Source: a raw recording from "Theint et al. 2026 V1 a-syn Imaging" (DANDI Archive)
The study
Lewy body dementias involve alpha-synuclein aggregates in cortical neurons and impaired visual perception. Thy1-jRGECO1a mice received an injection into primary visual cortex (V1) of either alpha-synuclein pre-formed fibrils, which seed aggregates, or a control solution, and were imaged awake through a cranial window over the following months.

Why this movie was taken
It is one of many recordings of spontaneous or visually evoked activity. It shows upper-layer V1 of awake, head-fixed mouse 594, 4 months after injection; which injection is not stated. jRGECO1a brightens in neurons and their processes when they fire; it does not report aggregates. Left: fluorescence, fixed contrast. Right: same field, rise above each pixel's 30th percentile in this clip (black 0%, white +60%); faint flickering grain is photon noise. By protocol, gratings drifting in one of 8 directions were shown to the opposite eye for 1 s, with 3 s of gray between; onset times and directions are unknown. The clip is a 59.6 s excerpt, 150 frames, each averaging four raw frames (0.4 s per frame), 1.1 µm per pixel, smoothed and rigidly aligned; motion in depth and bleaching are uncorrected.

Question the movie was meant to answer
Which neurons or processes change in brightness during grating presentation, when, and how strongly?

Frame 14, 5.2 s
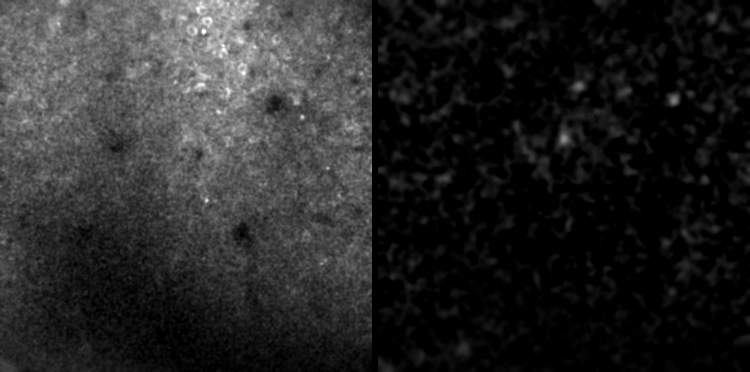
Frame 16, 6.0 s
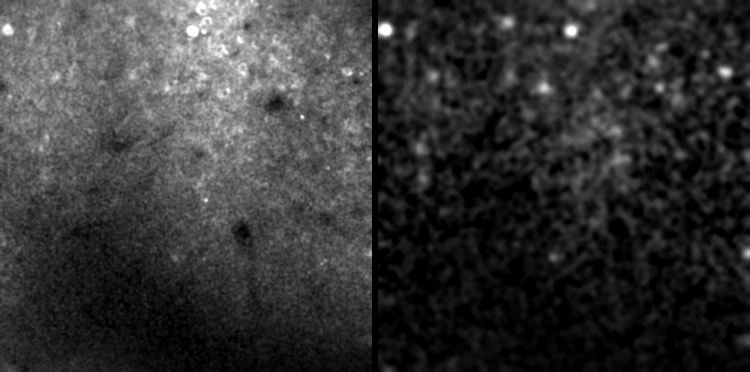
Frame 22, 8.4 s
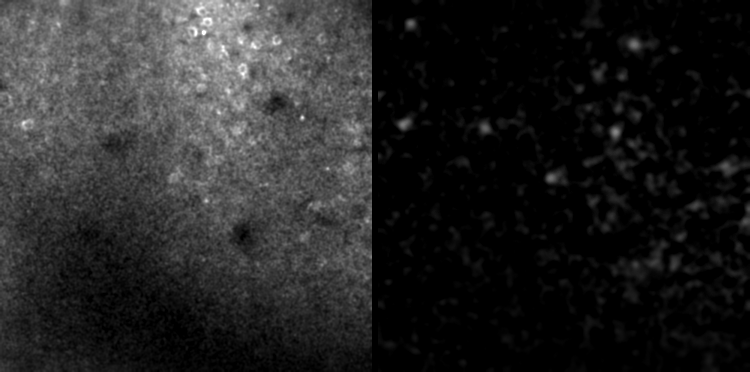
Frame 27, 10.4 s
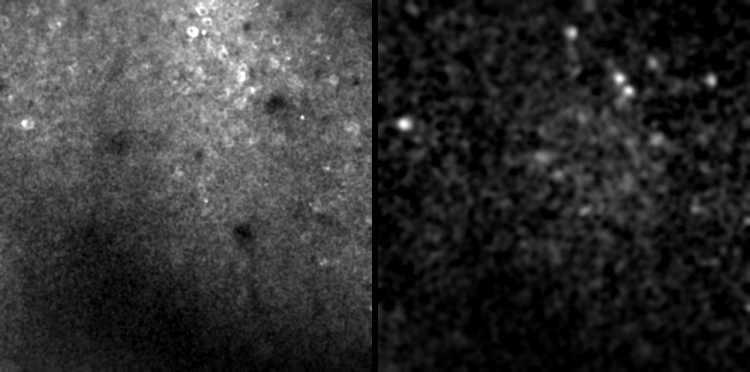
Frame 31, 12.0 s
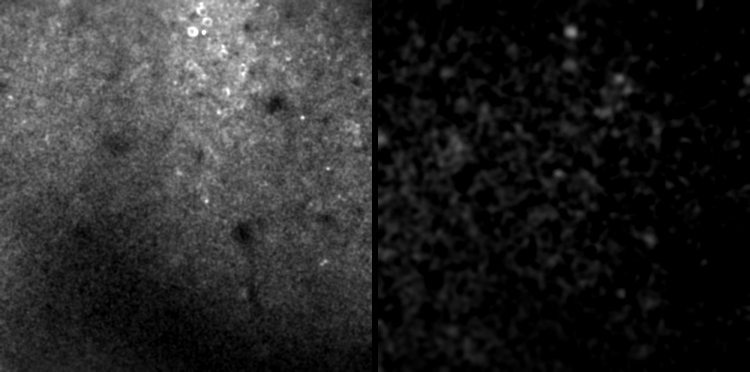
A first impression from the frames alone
Two neurons may keep a common 4 s phase even though the field as a whole does not. Seen: the neuron right of the upper gap peaks at 3.6, 7.6, 23.6 and about 35.6 s, each a whole multiple of 4 s apart. The left-side cluster cell starts bursts at 15.2, 23.2, 35.2 and 43.2 s, also whole multiples of 4 s apart and 0.4 s earlier in the same cycle. The notes judged this cell to fire at varying phases, and field-wide 4 s power is close to chance. Known: gratings were shown every 4 s by protocol, and a tuned cell responds on only some trials. Inference: a few neurons could be visually locked while neuropil is dominated by behavioural state, so averaging the field would hide them. Against it: the left-side cell also starts bursts at 6.0 and 10.4 s, off this phase; the gap neuron is weakly raised at 4.8-5.2 s; and the phase was picked after looking.

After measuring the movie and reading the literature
One V1 neuron clearly follows the grating cycle
Of two neurons picked by eye, one clearly brightens at a fixed moment of the 4-second grating schedule and the other only doubtfully, and roughly 20 of 143 bright spots in the field show the same rhythm, so this looks like ordinary visual responding on some trials.

What could not be tested comes first: grating onsets and directions are not in the file and the full recording was unavailable, so stimulus drive is inferred from period and controls.

The first reader suspected that two neurons kept a 4 s beat that the field lacked. One of the two holds up. The neuron beside the upper vessel gap brightens by 31-74% at 3.6, 7.6, 23.6 and 35.6 s, as described, and again at 43.2 s, with off-beat events at 5.2, 26.4, 28.4 and 37.6 s. Rotating each 4 s segment independently gives p=0.0002, and 0.001-0.003 after removing field-wide brightness and a focus index. It responds on 5 of 15 cycles. The left cluster cell is doubtful: 6 of 12 onsets fall off the beat, its p is 0.03 before cleaning and 0.055-0.09 after, and 0.09 without the reader's examples.

The field is mixed. Of 143 bright spots, 31 have p<0.05 at 4.0 s. Removing field-wide brightness cuts this to 20, still above the 4-7 of 143 found at off-cell spots, but only about 3 then pass false-discovery control. The fluorescence-like field change is not locked (p=0.71), which agrees with the reader. What is locked field-wide is a pulse of about 2.6 units, nearly equal in dark and bright tissue, in the same bin in 11 of 15 cycles. Stray screen light is the likeliest cause, at about 65%; additive terms in two other mice leave out-of-focus signal possible.

The 4 s rhythm appears in four of four grating clips and neither of two black-screen clips. Averaging, excerpting and encoding were the same for all, so they do not explain it. The gap neuron is brightest in the pulse frame and the next, and does not follow the pulse trace (r=-0.04). A weakly locked focus index is reported (p=0.0026), but the gain of fixed structure is not locked (p=0.98).

The best explanation is ordinary grating responses in some V1 neurons on some cycles, with state-related bursts on top. Direction tuning is untested, and population patterns did not repeat after eight cycles. Grating responses are established for this indicator line (PMC6181368) and about half of superficial mouse V1 neurons show them (PMC7092962). The source preprint could not be opened. Nothing here shows an effect of fibrils.

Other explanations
1. Chance after picking the phase by eye. Gap neuron: unlikely, about 5% (rank 2-4 of 143; but p=0.001-0.003 after cleaning does not by itself survive a strict correction for 143 cells). Left cell: about 35-40%.
2. Field-wide additive light leaking into ROI traces. Explains part of the ROI count (34 falls to 20 of 143 after removal) but not the gap neuron: pulse about 2.6% of its F0 (101), peaks 31-74%, correlation with the additive trace -0.04, p=0.0012 after removal. About 2% for that cell.
3. Stimulus-locked motion in depth. A structure-correlation index is weakly locked in this movie (p=0.0026, about 1% swings), but the gain of fixed structure is not (p=0.98), which argues against a real focus change here. In 594 at 3 months that gain is locked (p=0.0005, 5% dip), so motion may inflate that session's count: 34 falls to 16 of 120 with the focus index removed. About 5% for the gap neuron.
4. Arousal with a coincidental 4 s rhythm. Under 3%: multiplicative field change is not locked here and the period recurs in 4 of 4 grating and 0 of 2 black-screen movies. State probably adds off-phase bursts (correlation with field modulation 0.31 and 0.28).
5. Neuropil rather than somata. Possible for many weak ROIs: off-cell spots also exceed chance in 693 (21-27 of 149) and 969 (30-42 of 150).

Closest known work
Nearest: PMC6181368 (opened at keyword passages). Same indicator line; V1 neurons responding to gratings in 8 directions, with single-trial traces in its Fig. 3b. Differs: light anesthesia, no fibrils, logged stimuli.
PMC7092962 (opened at passages): about half of superficial layer 2/3 mouse V1 neurons respond to gratings. Differs: other indicator, long stimuli, logged times.
PMC8285106 (opened at passages): awake mouse V1 imaging that scores responsiveness by response reliability with a 25% threshold.
PMC8643497 (opened at passages): cortical two-photon imaging after alpha-synuclein seeding; visual, drifting and grating matched only its reference list.
PMC4299654 (opened at passages): stimulus-analysis software; returned passages say nothing on screen-light contamination.
Left as new: nothing biological. Recovering stimulus phase from an additive pulse was not found in print in two searches, but its optical cause is untested.

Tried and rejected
Tests the claim needs but that cannot be run: alignment to logged grating onsets, directions, and the rest of the raw recording.
Circular shift of one trace as the null (the reader's proposal): rejected, since it leaves clustering at a fixed period almost unchanged; each 4 s segment was rotated independently.
One common phase for all ROIs: not supported (alignment rank 20 of 57 at 4 s).
Eight-cycle repeat of direction order: absent here (r=0.02, p=0.16), r=0.12 in 594 at 3 months, none in 693 (-0.03), r=0.35 in 969.
Bright-region mean locked: no (p=0.22), while the dark region is (p<0.001).
Additive pulse unique to mouse 594: no. An additive term is also locked in 693 (p=0.01) and 969 (p=0.0003), where multiplicative change is locked too (p=0.009 and 0.0003), so stray light and out-of-focus signal are not fully separated.
An averaging or encoding artefact with a 10-frame period: unlikely; all clips were made the same way, black-screen clips lack it, and the phase differs between clips.

